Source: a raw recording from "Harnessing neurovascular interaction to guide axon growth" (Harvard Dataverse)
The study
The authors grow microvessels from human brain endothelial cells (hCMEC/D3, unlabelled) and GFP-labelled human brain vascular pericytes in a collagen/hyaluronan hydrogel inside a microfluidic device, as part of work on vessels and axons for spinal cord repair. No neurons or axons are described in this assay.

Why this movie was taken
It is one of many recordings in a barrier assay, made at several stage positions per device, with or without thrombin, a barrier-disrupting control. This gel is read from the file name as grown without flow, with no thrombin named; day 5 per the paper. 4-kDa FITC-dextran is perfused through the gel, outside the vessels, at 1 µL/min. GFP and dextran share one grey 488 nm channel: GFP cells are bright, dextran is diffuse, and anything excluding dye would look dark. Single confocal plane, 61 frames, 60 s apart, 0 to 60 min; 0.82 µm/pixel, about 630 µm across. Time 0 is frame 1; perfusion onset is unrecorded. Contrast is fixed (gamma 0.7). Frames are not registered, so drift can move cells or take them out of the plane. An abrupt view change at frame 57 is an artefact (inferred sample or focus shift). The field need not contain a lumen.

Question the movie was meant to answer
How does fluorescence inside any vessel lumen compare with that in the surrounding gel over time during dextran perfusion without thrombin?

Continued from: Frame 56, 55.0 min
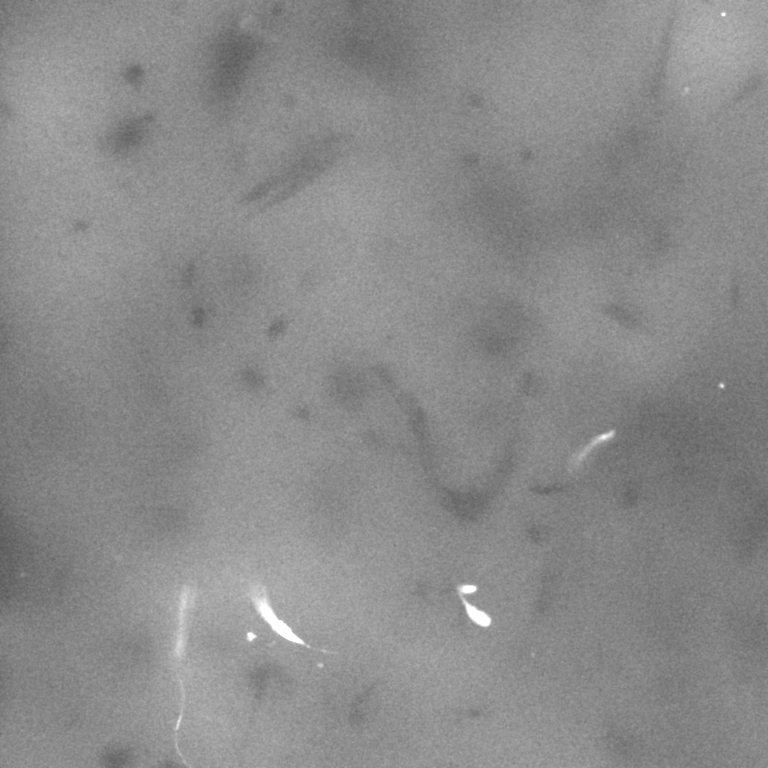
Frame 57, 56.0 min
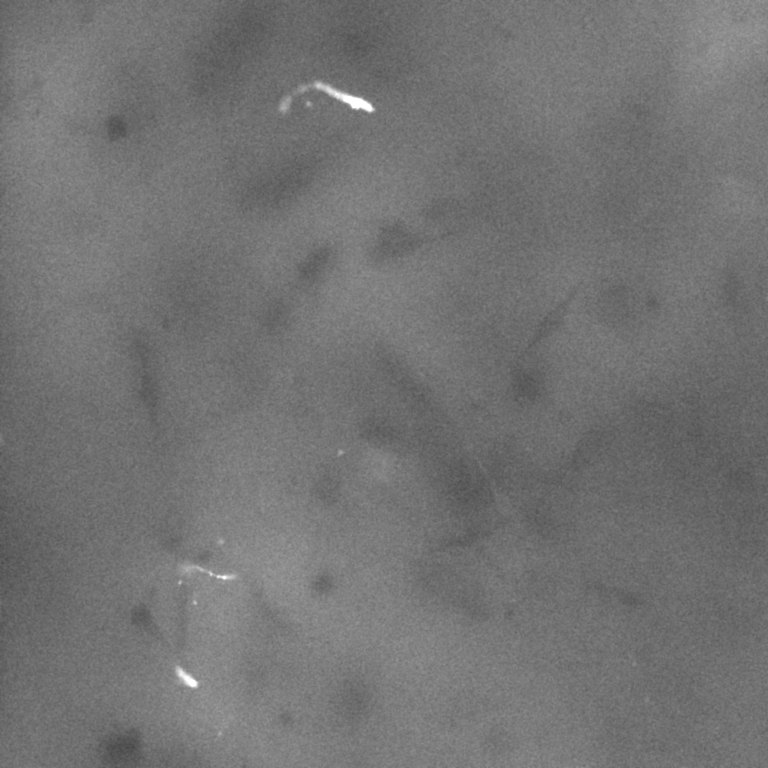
The same stretch of gel is probably being sampled at a different depth, rather than its cells rearranging. Pericytes cannot leave and be replaced by others within a minute, so this switch says nothing about migration, death or retraction. Blurred streaks, some 6-13% darker than their surroundings, now lie where the bright pericytes were, and a smeared band follows the U's left arm and base, which favours a focus shift with little sideways movement.

Those streaks matter: cells known to be pericytes probably darken a neighbouring plane by excluding dye or blocking light. Some of the diffuse dark patches described earlier may likewise be shadows of cells at other depths, and pericytes as well as endothelium.

The gel's dextran signal drops by about a quarter everywhere at once, which fits weaker light from the new depth better than tracer loss. The pericytes here include one with a hooked process and a thin, beaded strand. A very faint, probably GFP-positive thread also runs beside the smeared base of the U; it could be a pericyte process near the presumed cord, although one plane cannot show contact. No closed lumen appears, and intensities cannot be compared across the jump.

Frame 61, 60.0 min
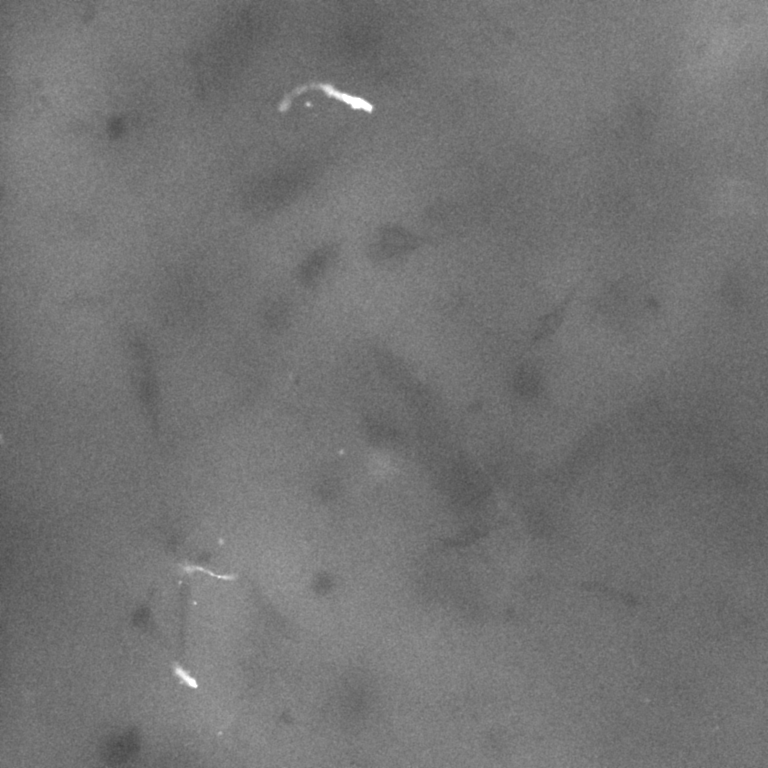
Dextran in this newly sampled plane holds steady for the last four minutes, as expected if supply and spread are still balanced, though so short a window cannot exclude slow change. The dark cell bodies show no progressive filling.

One body below and to the right of the hooked pericyte, roughly 40 µm across, hints at a dark rim around a slightly lighter centre by 59-60 minutes. The centre gains only about 2% relative to the rim, no more than the scatter of plain gel, so neither a lumen forming nor dye leaking in can be read from it. It could be a flattened cell or a small vessel cut across.

The pericytes neither contract nor retract. Over the hour, dextran loaded the gel and levelled off while many presumed cells stayed dark, showing dye exclusion by cells. Without a confirmed lumen, this field cannot say whether the endothelial barrier was tight or leaky.

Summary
Brain endothelial cells and pericytes share a gel perfused with 4-kDa dextran. Intact membranes should exclude the tracer from cytoplasm, while endothelial junctions should slow its entry into any lumen. The gel loaded almost evenly across the field, fastest at about 3-6 minutes, then ever more slowly, and reached a plateau only at about 42 minutes as supply and spread came into balance. As it brightened, dark cell-sized bodies and a U-shaped band, visible by 4-5 minutes, gained contrast; the clearest stayed at a nearly constant 70-80% of gel brightness to 55 minutes, so they showed little or no filling. These are probably dye-excluding cells, many perhaps endothelial, though shadows from other depths contribute. At least one was probably a pericyte: a dim GFP-positive cell brighter than the gel at the start, darker than it from about 10 minutes. The band and paired strands kept their shape throughout. The larger GFP-labelled pericytes showed no clear contraction; one beaded process dimmed from about 24 minutes, more likely by slow focus drift than withdrawal. One small GFP-positive body changed shape repeatedly between about 27 and 55 minutes. At 56 minutes the view jumped, probably to another depth, so brightness and cell positions cannot be compared across it.

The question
Not at all. The movie shows dextran loading the gel, but no confirmed lumen in which to measure it. From 5 to 55 minutes, the space inside the U stayed within about 5% of the surrounding gel. Because the U was open, that space is probably gel, so the match is not evidence of leak. The band itself stayed darker, as at 24 and 48 minutes, but a solid cord would look the same as a narrow sealed vessel. The dark-rimmed body at 59-60 minutes could be a flattened cell or a small vessel, but its lighter centre is within noise. The barrier could be tight or leaky; in other work, hCMEC/D3 monolayers are only moderately restrictive (PMC7449095).

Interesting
1. The U-shaped band, with a steady side strand on its left arm, could be a multicellular endothelial cord that has not opened a lumen. Confidence is moderate for a cellular structure, low for its identity. A z-stack with CD31 and ZO-1 staining, plus a second tracer perfused inside any open vessel, would test this.

2. Many dye-excluding bodies look isolated, and at 24 and 48 minutes the nearest bright pericytes lie tens of micrometres from the U. Network assembly and pericyte recruitment may be incomplete. Confidence is low, because one plane hides connections, some dark bodies are probably dim or out-of-focus pericytes, and at the depth seen from 56 minutes a very faint, probably GFP-positive thread runs beside the U's base. 3D imaging with endothelial and pericyte markers, comparing static and flow-grown gels, could measure connection and coverage.

3. The small GFP-positive body beside the beaded pericyte, about 8 µm across, may be blebbing. Confidence is moderate that its shape changes, low for the cause, since a tumbling fragment fits too and one frame a minute is too slow to follow single blebs. Faster z-stacks could separate these; blebbistatin would test actomyosin dependence, and annexin V with propidium iodide would test for dying cells.

